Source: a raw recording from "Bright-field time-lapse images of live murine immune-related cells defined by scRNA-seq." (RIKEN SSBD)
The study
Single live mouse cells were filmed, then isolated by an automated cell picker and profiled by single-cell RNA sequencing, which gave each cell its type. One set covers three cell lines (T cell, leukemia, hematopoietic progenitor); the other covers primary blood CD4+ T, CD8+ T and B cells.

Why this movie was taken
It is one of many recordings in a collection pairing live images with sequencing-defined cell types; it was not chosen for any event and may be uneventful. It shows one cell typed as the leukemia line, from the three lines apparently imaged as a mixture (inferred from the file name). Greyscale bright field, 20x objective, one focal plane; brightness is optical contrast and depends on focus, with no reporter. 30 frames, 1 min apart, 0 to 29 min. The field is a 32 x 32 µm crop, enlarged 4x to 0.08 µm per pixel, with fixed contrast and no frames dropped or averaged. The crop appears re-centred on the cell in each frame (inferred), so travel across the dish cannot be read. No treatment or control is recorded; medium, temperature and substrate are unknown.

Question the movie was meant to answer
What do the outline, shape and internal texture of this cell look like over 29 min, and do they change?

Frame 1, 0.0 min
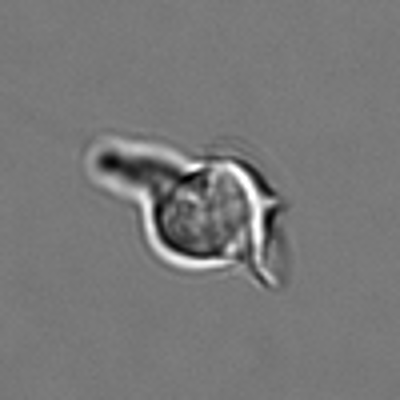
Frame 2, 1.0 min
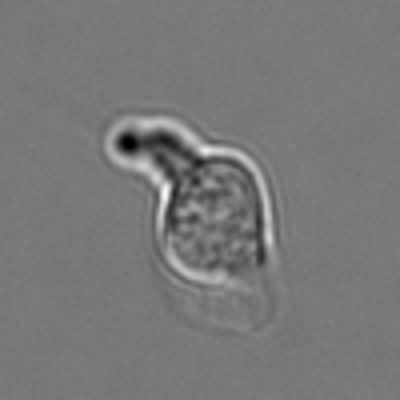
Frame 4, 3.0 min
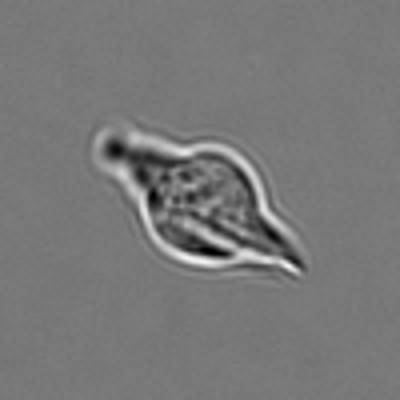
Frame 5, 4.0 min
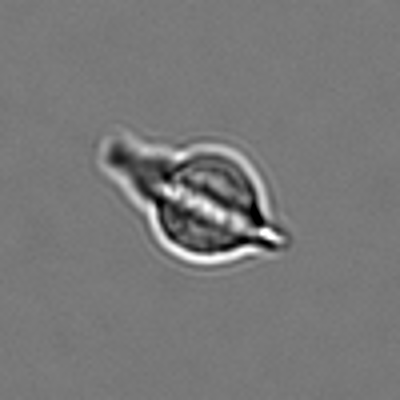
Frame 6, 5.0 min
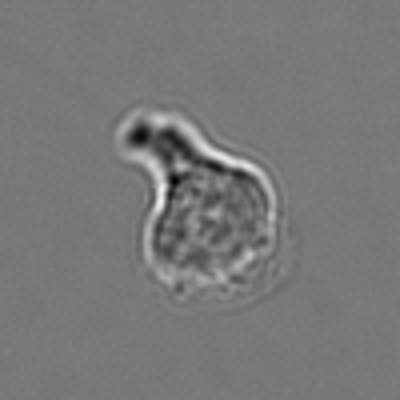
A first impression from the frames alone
A roughly 20 µm excursion and partial return in three minutes while the lamella is folded into a ridge. Seen: the broad sheet at 2 min becomes a point with straight ridges at 3 min and one ridge across the body at 4 min, and a spread sheet is back at 5 min. The notes, measuring against the fixed background texture, put the moves at about 7 and 13 µm out and 12 µm back, with the trailing line swinging about 10°. Inference: a loosened cell was carried off and pulled back by an elastic rear tether, then re-spread once its front touched down. Established: leukocyte membrane tethers can stretch over such distances and recoil. Alternatives are a brief reversal of fluid flow, or a stage-positioning error if the texture belongs to the camera. The coincident folding and line rotation argue against pure stage error but do not exclude it.

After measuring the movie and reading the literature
Leukemia cell swept out, then partly back
Once in one movie, a mouse leukemia cell shifted about 20 µm across its dish in two minutes as its front sheet folded away, then came back about 12 µm in the next minute and spread again; a faint line ran from its tail, but whether that line pulled it back was not tested.

What pulled the cell back is untested: no neighbour is in the crop, sampling is once a minute, and load on the line cannot be measured. The claim below covers one event in one cell, in 1 of 6 movies and 0 of 3 other leukemia cells.

The cell is polarised, with a stalk at upper left, a thin sheet at lower right, and a faint line behind the stalk. Its travel must be read from background grain, because the crop follows it. Matches are sharp and mutually consistent. It moved 7.8 and 12.8 µm out, then 12.3 µm back by 5 min, ending 8.5 µm from its 2-min position. Its usual step is 1.2 µm. The first reader's distances are right.

The sheet disappears and ridges cross the body at 3 and 4 min; the sheet is back at 5. A similar fold at 0 min is followed by little movement, and ridges do not track step size in three other leukemia movies. The fold's timing is therefore only suggestive. The reported 10° swing of the line depends on how the line is fitted and is not confirmed.

Could cropping, enlargement or the stage have made this? Frames were not averaged or dropped; re-centring is what registration undoes. The remaining question is whether the grain belongs to dish or camera. The trailing line answers it: over 57 non-independent pairings it sits within 1.9 px of a dish-fixed position, against 8.7 px if carried by the cell and 4.0 if carried by the stalk tip. A stage jump would then move cell and grain together and not register, so stage error is unlikely, though frame 5 alone does not discriminate.

The line is still detectable at 3 min (0 of 200 null searches as strong) and probably at 4 min (2 of 200). I favour lost front grip, passive displacement and recoil on the rear fibre at 40%, chiefly because the cell moved backward without repolarising. Reversed flow (28%) and an active lunge (22%) remain serious. A round, tail-less cell on another plate moved 140 µm one way, and other leukemia cells take steps of 8-11.5 µm. Against my reading, a gentle current gives roughly a thousandth of the force needed to draw a tether.

The record has no paper, and none was found. Long, load-bearing, retractable tethers are established in rolling neutrophils. What is left is an unusual single instance. The uncropped field from 2 to 5 min would decide between flow and a cell event.

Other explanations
1. Flow that reversed, fibre idle: about 28%. For: plate7_69, a round tail-less cell, moved 140 µm net one way at up to 11.4 µm/min, compatible with drift. Against: it never reversed, and is a different plate and cell type.
2. Active lunge and retraction: about 22%. For: the 3 other leukemia cells have maximum steps of 8.2, 10.1 and 11.5 µm/min. Against: the largest step here coincides with the missing sheet, and the return is backward without repolarising.
3. Stage or crop error: about 5%. If grain and line both belong to the dish, a stage jump moves cell and grain together and would not register. At crop column 3, frame 6 line: observed 13.5 px, dish-fixed 14.0, carried 21.4, carried with tip 18.2. Frame 4: observed 26.6; 28.1, 21.4, 23.6. Frame 5 is ambiguous: observed 23.7; 21.9, 21.4, 25.2. The longer straight-line test of a check missed frame 5 by 4.7-9.7 px, as expected only if the line no longer followed a straight continuation.
4. Mis-ordered or spliced frames, or other: about 5%. Grain is continuous and frame 5's position is never revisited.

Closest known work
Nearest opened: PMC8230032 (passages read), review of neutrophil tethers. Same: ~20 µm rear tethers, and long tethers retract given time. Differs: rolling neutrophils under imposed flow.
PMC4928115 (passages read): mouse neutrophils at 10 dyn/cm² form 2-30 µm tethers; a break gives a forward microjump, so tethers bear load. Differs: forward jump, no return, strong flow.
PMC3514515 (could not be opened; cited): title 'Tangential tether extraction and spontaneous tether retraction of human neutrophils'. By title the closest; content unchecked.
PMC6414652 (abstract only): matrix recoil causes sudden movement of cells on fibres.
PMC11473597 (abstract only): migrating cells leave retraction fibres.
Left as new: only the setting, one crawling leukemia cell with no recorded flow making a partial return beside its own trailing line.

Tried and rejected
Anchor triangulation: lines almost parallel, solution unstable, so no tether length claimed. Automatic stalk-tip finding failed in several frames and was reseeded by eye. The first null for the line used fewer configurations than the real search; repeated with a match, frame 5 weakened from 0 of 150 to 2 of 200, and in the first null the raw lines of frames 2 and 8 reached only p 0.05-0.06. Ridge index against step: rho 0.40, p 0.03 here, but -0.16, -0.11 and 0.11 in three other leukemia movies, so no general link. Shared camera pattern between movies: none found, a weak test since crops may not overlap on the sensor. plate9_68 12>13 failed as a direct pair, then resolved through bridging frames.

